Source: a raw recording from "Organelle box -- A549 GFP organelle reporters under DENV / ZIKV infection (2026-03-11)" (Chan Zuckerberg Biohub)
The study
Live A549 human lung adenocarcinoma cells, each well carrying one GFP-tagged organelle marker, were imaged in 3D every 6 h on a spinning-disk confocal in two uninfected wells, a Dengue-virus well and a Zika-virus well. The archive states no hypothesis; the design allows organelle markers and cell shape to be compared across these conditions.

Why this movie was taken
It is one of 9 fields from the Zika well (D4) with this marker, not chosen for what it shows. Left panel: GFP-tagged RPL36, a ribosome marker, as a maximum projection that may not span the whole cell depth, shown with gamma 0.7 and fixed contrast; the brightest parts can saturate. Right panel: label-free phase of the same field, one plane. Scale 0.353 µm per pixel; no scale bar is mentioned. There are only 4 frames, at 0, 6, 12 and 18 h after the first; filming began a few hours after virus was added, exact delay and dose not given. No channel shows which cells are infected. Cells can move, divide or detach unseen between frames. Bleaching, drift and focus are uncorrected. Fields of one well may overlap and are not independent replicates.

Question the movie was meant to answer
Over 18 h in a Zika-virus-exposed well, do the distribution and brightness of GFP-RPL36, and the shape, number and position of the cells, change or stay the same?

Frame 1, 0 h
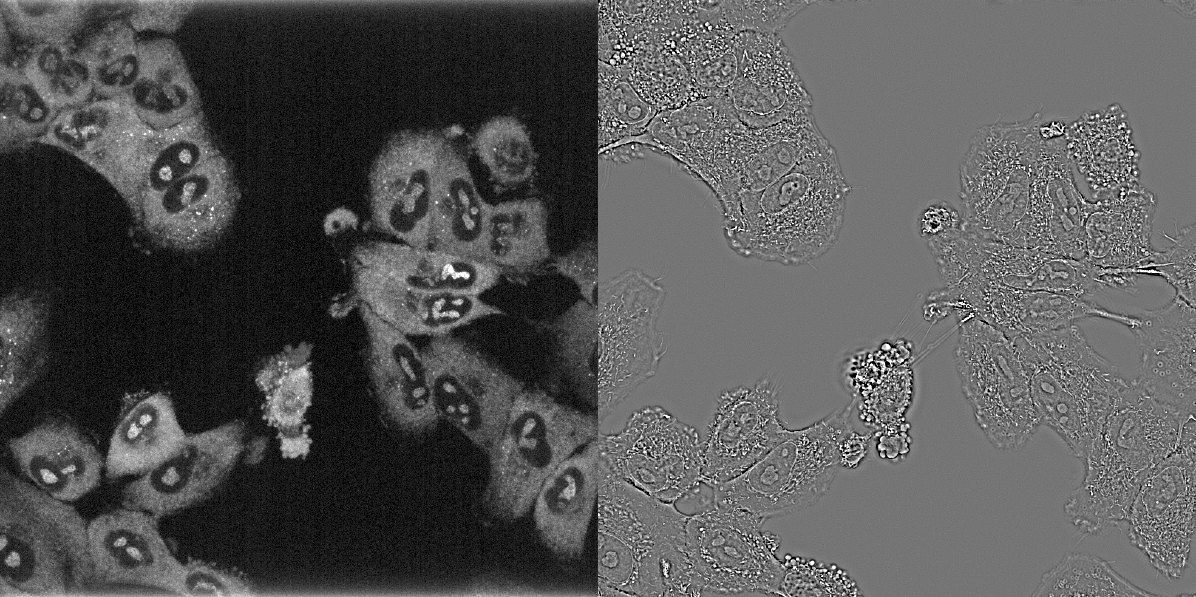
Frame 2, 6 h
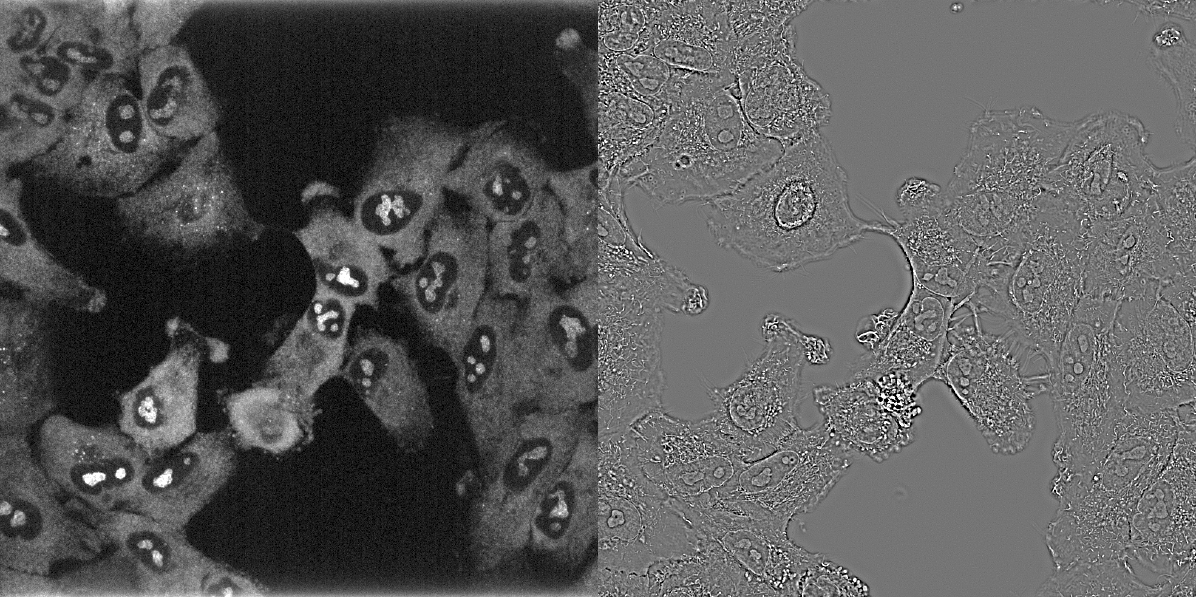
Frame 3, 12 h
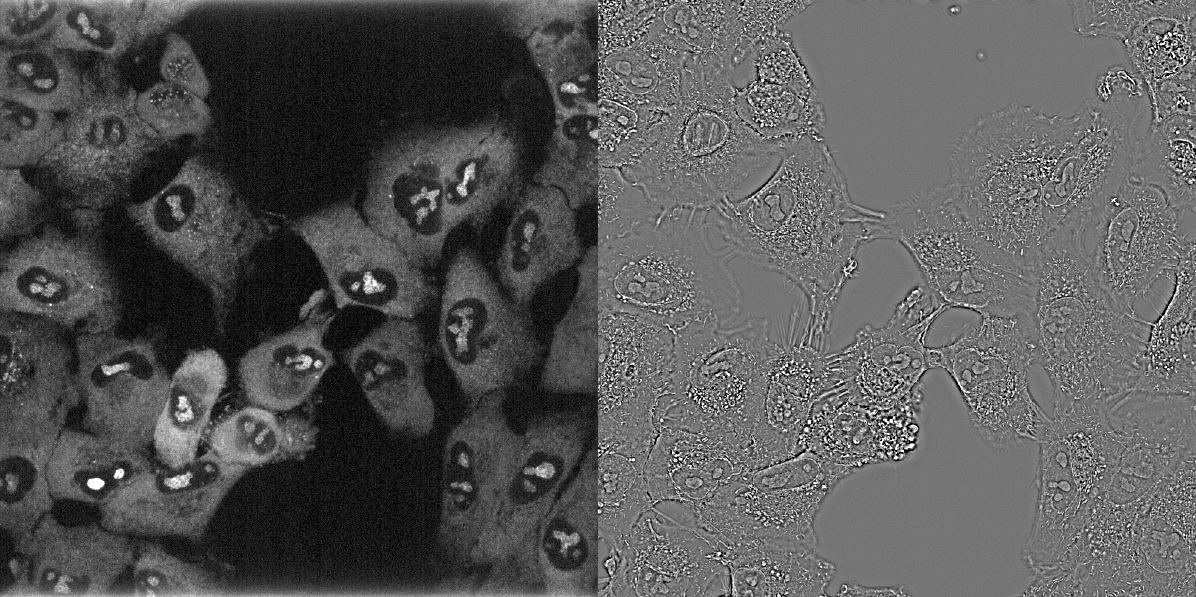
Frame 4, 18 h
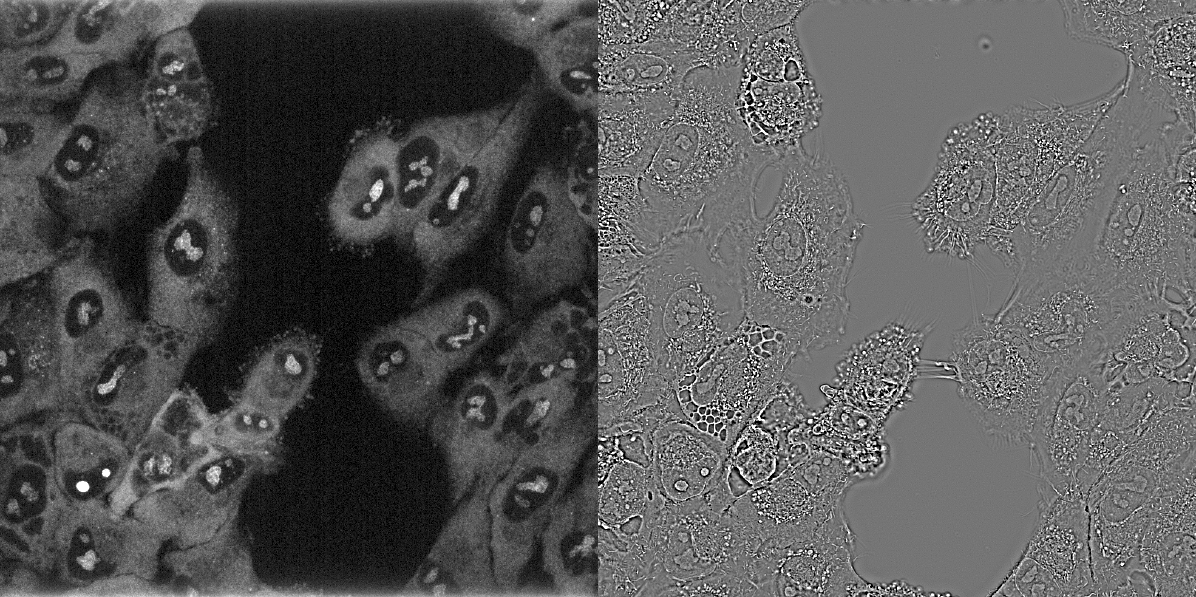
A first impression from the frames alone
Large RPL36-excluding vacuoles appear by 18 h in some cells but not in their neighbours. Seen: at 18 h the cytoplasm of several cells is packed with round compartments that exclude RPL36 and have sharp phase outlines, while adjacent cells keep smooth cytoplasm. The earlier frames show no comparable crowding. My notes found similar cells in two other fields of this well and none this severe in three uninfected fields. Known: Zika can cause paraptosis-like, ER-linked vacuolation in other human cells. Inference: the patchiness could follow asynchronous infection, but swollen endolysosomes, macropinosomes or a well effect remain possible. Nucleoli persist where nuclei are visible, so severe cytoplasmic swelling can occur without loss of RPL36 from nucleoli.

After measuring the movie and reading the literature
Zika-well cells fill with vacuoles by 18 hours
In all three fields examined from one Zika-exposed well, a minority of lung cells show clusters of compartments poor in a ribosome marker at 18 hours but not at 12, which resembles the vacuolation Zika is already known to cause in other human cells, although nothing here shows which cells are infected.

What is missing comes first. No test here shows which cells are infected or what membrane bounds the compartments, and every Zika field comes from one well. Antigen staining, ER and LAMP1 markers, another infected well and blind counts are needed; none could be run with these movies.

A549 cells carrying a ribosome marker were filmed every 6 h. At 18 h about five to seven cells of this field, counted by eye and not blind, contain clusters of sharp-walled compartments with reduced GFP-RPL36. The best is a spread cell at lower left with honeycomb patches beside a nucleus that still has its nucleolus. Its lumens read about 0.07-0.14 against 0.17 in a neighbouring cytoplasm patch and 0.024 off cells: depleted, not empty. Some right-middle shapes may be gaps or nuclear lobes.

The tracked places at 12 h lack clear lumens. The probable precursor of the honeycomb cell then had a crescent nucleus around a granular mass; identity across the gap is inferred from a recognisable neighbour.

By eye the change is in 3 of 3 Zika fields at 18 h, milder in one, and in 0 of 2 uninfected fields; attached cells of one dengue field lack it. Measurement supports this less firmly. A strict detector finds 9, 3 and 2 objects in Zika fields and 0, 0 and 0 elsewhere at 18 h, but earlier frames give 0-2, so only the main field is clear, and some hits fall outside vacuolated cells. A loose detector scores dengue highest. Intermediate settings mostly favour Zika but also mark debris-like dengue cells and the main field at 0 h; in one, ZIKV_2 falls below dengue.

Could processing create it? The GFP is a maximum projection, which tends to fill holes rather than make them, but it may not span the cell, so thin cytoplasm or gaps can also look dark. The phase is one filtered plane, where edges can gain dark borders and focus matters; texture rose in every field. The honeycomb agrees in both channels, so an artefact is unlikely there. Sampling every 6 h hides onset and cell movement.

The likeliest cause is Zika vacuolation, inferred from timing, controls and precedent. The nearest paper opened reports vacuolation in Zika-infected myoblasts; others report it in neural progenitors, and a review summarises ER-derived vacuoles. Monel 2017 could not be opened. What is left as new is the A549 setting, the time window and the patchiness. Lysosomal or macropinocytic swelling and a well effect remain open. This is a real observation and probably an ordinary effect.

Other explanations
1) Swollen endolysosomes or macropinosomes, virus-linked or not (about 25%): packed peripheral lumens fit; GFP-RPL36 cannot separate them from ER; untested. 2) Well-specific stress such as medium, density or phototoxicity (about 25%): not excluded with one Zika well; against, two uninfected wells with the same frame spacing lack it and many neighbours look normal. 3) Generic dying cells (about 15%): some vacuolated cells are rounded and blebbed; the honeycomb cell is spread with nucleus and nucleolus visible. 4) Gaps, nuclear lobes or overlap: plausible for part of the right-middle group and for round GFP-dark bodies beside nuclei, which also occur in dengue; unlikely for the honeycomb. 5) Lipid droplets: unlikely, lumens are not phase-bright, though the phase is filtered. 6) Display or projection artefact: unlikely for the honeycomb, see full report. These overlap, so the figures need not sum to 100.

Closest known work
Nearest opened: PMC7508361 (passages read): strong vacuolation with caspase-independent death in Zika-infected primary human myoblasts, EM at 48 h. Same: vacuoles after Zika exposure of human cells. Differs: infection established, EM, other cell type.
PMC9555206 (passages read): Zika-infected neural progenitors, vacuole number up at 72 h after infection; EM.
PMC6971992 (review, passages read): summarises ER-derived vacuolation and paraptosis-like death.
PMC7697661 (passages read): vacuoles in infected neural progenitors, there called autophagic in the results.
PMC9431523 (passages read): Zika cytopathic effect in A549 by impedance and light microscopy; none of the returned passages mentions vacuoles.
PMC11496782 (passages read): label-free live imaging of Japanese encephalitis virus in Vero; perinuclear structures at 24 h, not these vacuoles.
Not opened: PMC5470047 (Monel 2017; not in the open collection), known only through papers citing it: massive ER-derived vacuolation in HeLa, fibroblasts and astrocytes. It is the primary precedent and may contain more than the citations show.
Left as new: only the A549 setting, the 12-18 h filming window and the same-field view of vacuolated and unvacuolated neighbours with RPL36 still in nucleoli.

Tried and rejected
Loose phase detector: marks 41-148 objects in every frame, most in dengue. Intermediate settings: Zika is higher at 18 h on three of four, but hits include debris-like cells in dengue and the main field at 0 h. Phase texture as a proxy: rises in all six fields. Crescent nuclei as an infection cue: judged by eye, also in dengue and unvacuolated cells, not counted. Ribosome signal on vacuole rims, which could favour ER: not resolvable at 0.353 um per pixel. ER-origin and dengue-difference claims were narrowed and probabilities lowered because the counts are weak outside the main field.

